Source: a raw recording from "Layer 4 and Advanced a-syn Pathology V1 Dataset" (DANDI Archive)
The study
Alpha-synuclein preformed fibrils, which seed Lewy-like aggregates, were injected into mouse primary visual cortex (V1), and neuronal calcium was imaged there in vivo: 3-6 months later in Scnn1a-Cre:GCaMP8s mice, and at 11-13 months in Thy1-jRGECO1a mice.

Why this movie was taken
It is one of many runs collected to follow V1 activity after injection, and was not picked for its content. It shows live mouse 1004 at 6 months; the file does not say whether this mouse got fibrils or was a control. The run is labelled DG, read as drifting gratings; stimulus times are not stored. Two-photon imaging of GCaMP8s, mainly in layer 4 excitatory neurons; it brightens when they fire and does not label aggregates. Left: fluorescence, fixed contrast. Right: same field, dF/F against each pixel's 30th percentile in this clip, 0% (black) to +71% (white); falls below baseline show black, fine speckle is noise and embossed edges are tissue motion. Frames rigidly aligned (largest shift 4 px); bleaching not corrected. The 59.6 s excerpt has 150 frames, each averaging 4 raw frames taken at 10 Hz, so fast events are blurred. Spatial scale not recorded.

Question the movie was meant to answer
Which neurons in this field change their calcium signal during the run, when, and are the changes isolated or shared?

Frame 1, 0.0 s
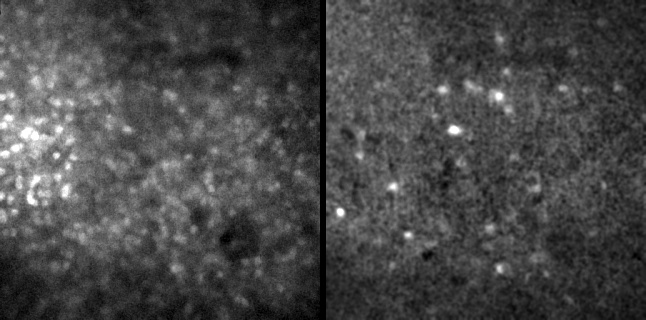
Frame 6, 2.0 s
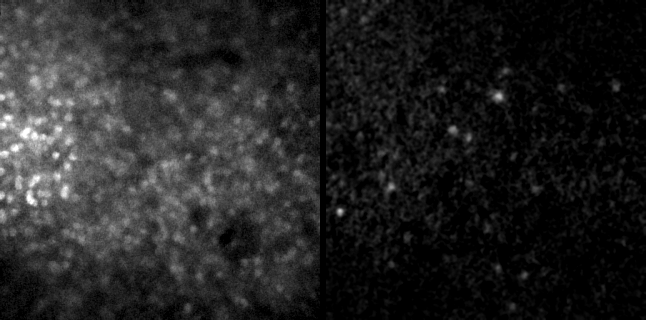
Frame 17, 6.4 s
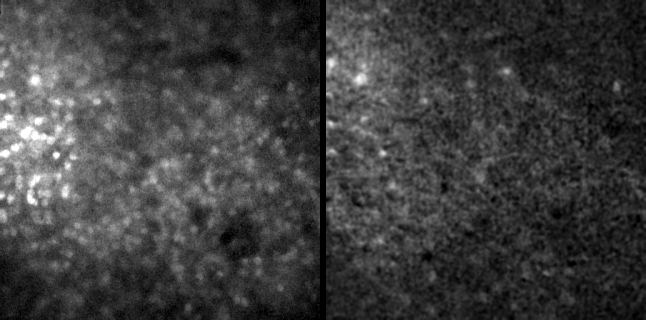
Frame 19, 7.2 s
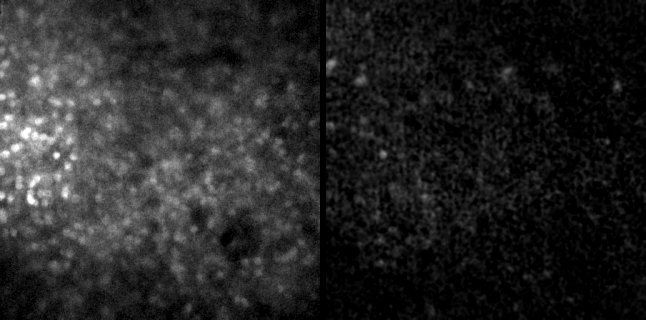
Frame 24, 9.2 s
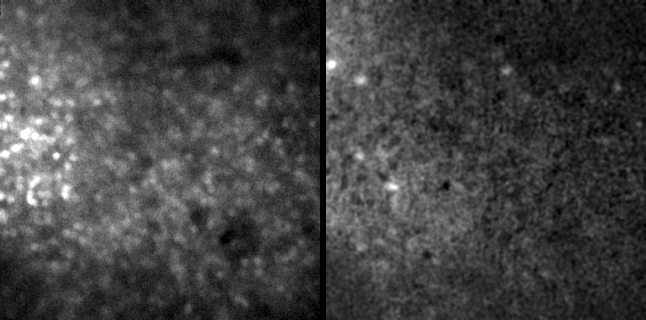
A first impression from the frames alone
Two of the most re-used neurons start as dark holes in the diffuse signal before their first activation. Frames: at the lowest cell's position a soma-sized spot sits below its surroundings at 0.0, 6.4 and 8.4 s. At the inner-side cell's position a similar spot is dark at 1.6, 4.8 and 8.4-10.0 s. The same positions are among the strongest responders at 11.6-14 s (lowest cell) and 25-29 s (both). Note 5 mentioned one such spot as a focus caveat, but the notes do not connect the two or follow them over time. Inference: these cells may have had lower tonic calcium or been inhibited before recruitment. Alternatively, a silent soma does not follow a neuropil rise and so looks dark, or the cell was slightly out of plane early and drifted in. The last reading would mean part of the changing cast reflects imaging depth.

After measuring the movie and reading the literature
Early dark spots reflect cells staying active later
Two nerve cells look like dark holes early in the movie because each picture is compared with a reference that includes their long later activity; the unprocessed picture shows no hole, so there is no sign that they were suppressed first.

Two tests that would settle cause could not be run: there is no z-stack, and stimulus times and the preceding 15.4 s are missing. One test went against my first account: lowering the baseline percentile does not remove the holes.

The observation holds. In the activity panel cells A and B are darker than their rings over the first 26 frames (-0.132, -0.124); none of 221 non-responding cells is as dark. Both respond from about 11-13 s.

In the fluorescence itself there is no hole. Both somata outshine their surroundings in 26 of 26 early frames and are roughly steady until they activate. The darkness is relative: after first responding, both stay above their early level in about 90% of frames, so a baseline drawn from the whole clip treats early quiet as below rest. Imposing that later time course on the 221 quiet cells recreates the depth; large events alone give only a quarter to a third of it. The same pattern occurs in 3 of 69 responders of mouse 1302, in 0 of 40 responders of four other movies, and in 0 of 1023 never-responding cells overall.

Processing and excerpting therefore matter. A whole-clip baseline on a 60 s excerpt, clipped at zero, can create the appearance, and a different window might not show it. Averaging four frames and rigid alignment would not be expected to create it (inference).

Of the reader's explanations, drift into focus is unlikely: static structure is stable, also beside the two cells. Failure to follow neuropil is at most a contributor: weakly coupled or equally bright non-responders do not show the hole (0 of 13 and 0 of 47 for A, 0 of 38 and 0 of 50 for B). Inhibition has no positive evidence, though a silent cell could not reveal it. Lower early calcium survives only in a relative sense and only for B: its late quiet level is 6-10% above its early one, and its hole survives a quiet late baseline, whereas A's falls within the control range. Since 5-6 of 14 responders show such a rise, it is not specific to cells with holes. Low before and raised after cannot be separated.

Early brightness did not predict later response (14 responders, 221 non-responders, p = 0.73). What is seen is that these two cells were active for most of the later clip; why is untested. The nearest paper opened discusses real negative deviations in calcium signals (PMC7815594); nothing new in biology is claimed beyond it. The source paper was not found.

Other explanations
Lower tonic calcium before recruitment: true only relative to the cell's own later level, and clearly only for B. With a quiet late baseline B keeps -0.133 (0 of 221 non-responders as deep), A -0.071 (5 of 221 as deep; not distinguishable). Whether B was low before or raised after cannot be told apart; about 15% that it marks a real pre-recruitment state. B's early soma/ring is at the 15th percentile of ROIs, A's at the 56th; 14 later responders and 221 non-responders do not differ (1.29, 1.23, p = 0.73).
Active inhibition: about 3%. No fluorescence dip is seen, but a silent cell cannot show one, so not excluded.
Soma not following neuropil: minor contributor (about 25%). For: slopes 0.64 (7th percentile) and 0.72 (18th); depth correlates with slope in non-responders (rho 0.31). Against as sufficient cause: hole of -0.10 or deeper in 0 of 13 non-responders with slope at or below A's, 0 of 38 at or below B's, and 0 of 47 and 0 of 50 brightness-matched to A and B.
Focus drift: about 3%. Static structure correlates 0.97-0.99 between 10-frame blocks, 0.96-1.00 near A and B; shifts at most 0.25 px. No z-stack, so a z-match could not be run.
Bleaching or neuropil decline alone: about 3%; 0 of 1023 never-responders have the hole.

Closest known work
Nearest opened: PMC7815594, Calcium Imaging and the Curse of Negativity (passages). Same: signals below a fluorescence baseline need interpreting, and pausing of tonic cells is one cause. Different: it argues for real inhibition, with zebrafish and simulations; the passages read do not treat holes made by later activity in the baseline. What is left here is a worked example, not a new biological finding.
PMC11017743 (passages): lidocaine reveals the true baseline of spontaneously active sensory neurons. Same principle that activity hides the resting level; other tissue.
PMC8643497 (passages): two-photon imaging of cortex after alpha-synuclein seeding, with neuropil correction and sliding 8th percentile. Similar model; the passages read mention no dark somata.
PMC5823956 (FISSA; abstract only, not opened): neuropil contamination of somatic traces.

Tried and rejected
My first claim that the percentile choice makes the hole was rejected by the 2nd-20th percentile test. My first claim that half of A's hole survives a late baseline was dropped: it lies within the non-responder range. Depth against later peak over all 274 ROIs gave no relation (rho -0.07, p = 0.27), nor did depth against baseline inflation (rho 0.11, p = 0.07); relations appeared only among quiet-start cells. Large events alone gave +0.004 and +0.005 with the ratio measure but -0.020 to -0.037 with the panel-type measure, so they contribute a little. Some cells elevated for long have shallower holes, e.g. mouse 1302 (96,108), 79% elevated, -0.045. Time-reversed holes: 2 of 39 here, 1 of 127 in the other five movies. Not possible: z-matching, stimulus alignment, the 15.4 s before the clip, and the full 150 s run. Left-panel intensity was recovered from 8-bit, gamma-coded pixels; the rebuilt dF/F correlates 0.87 with the displayed panel in frame 22.

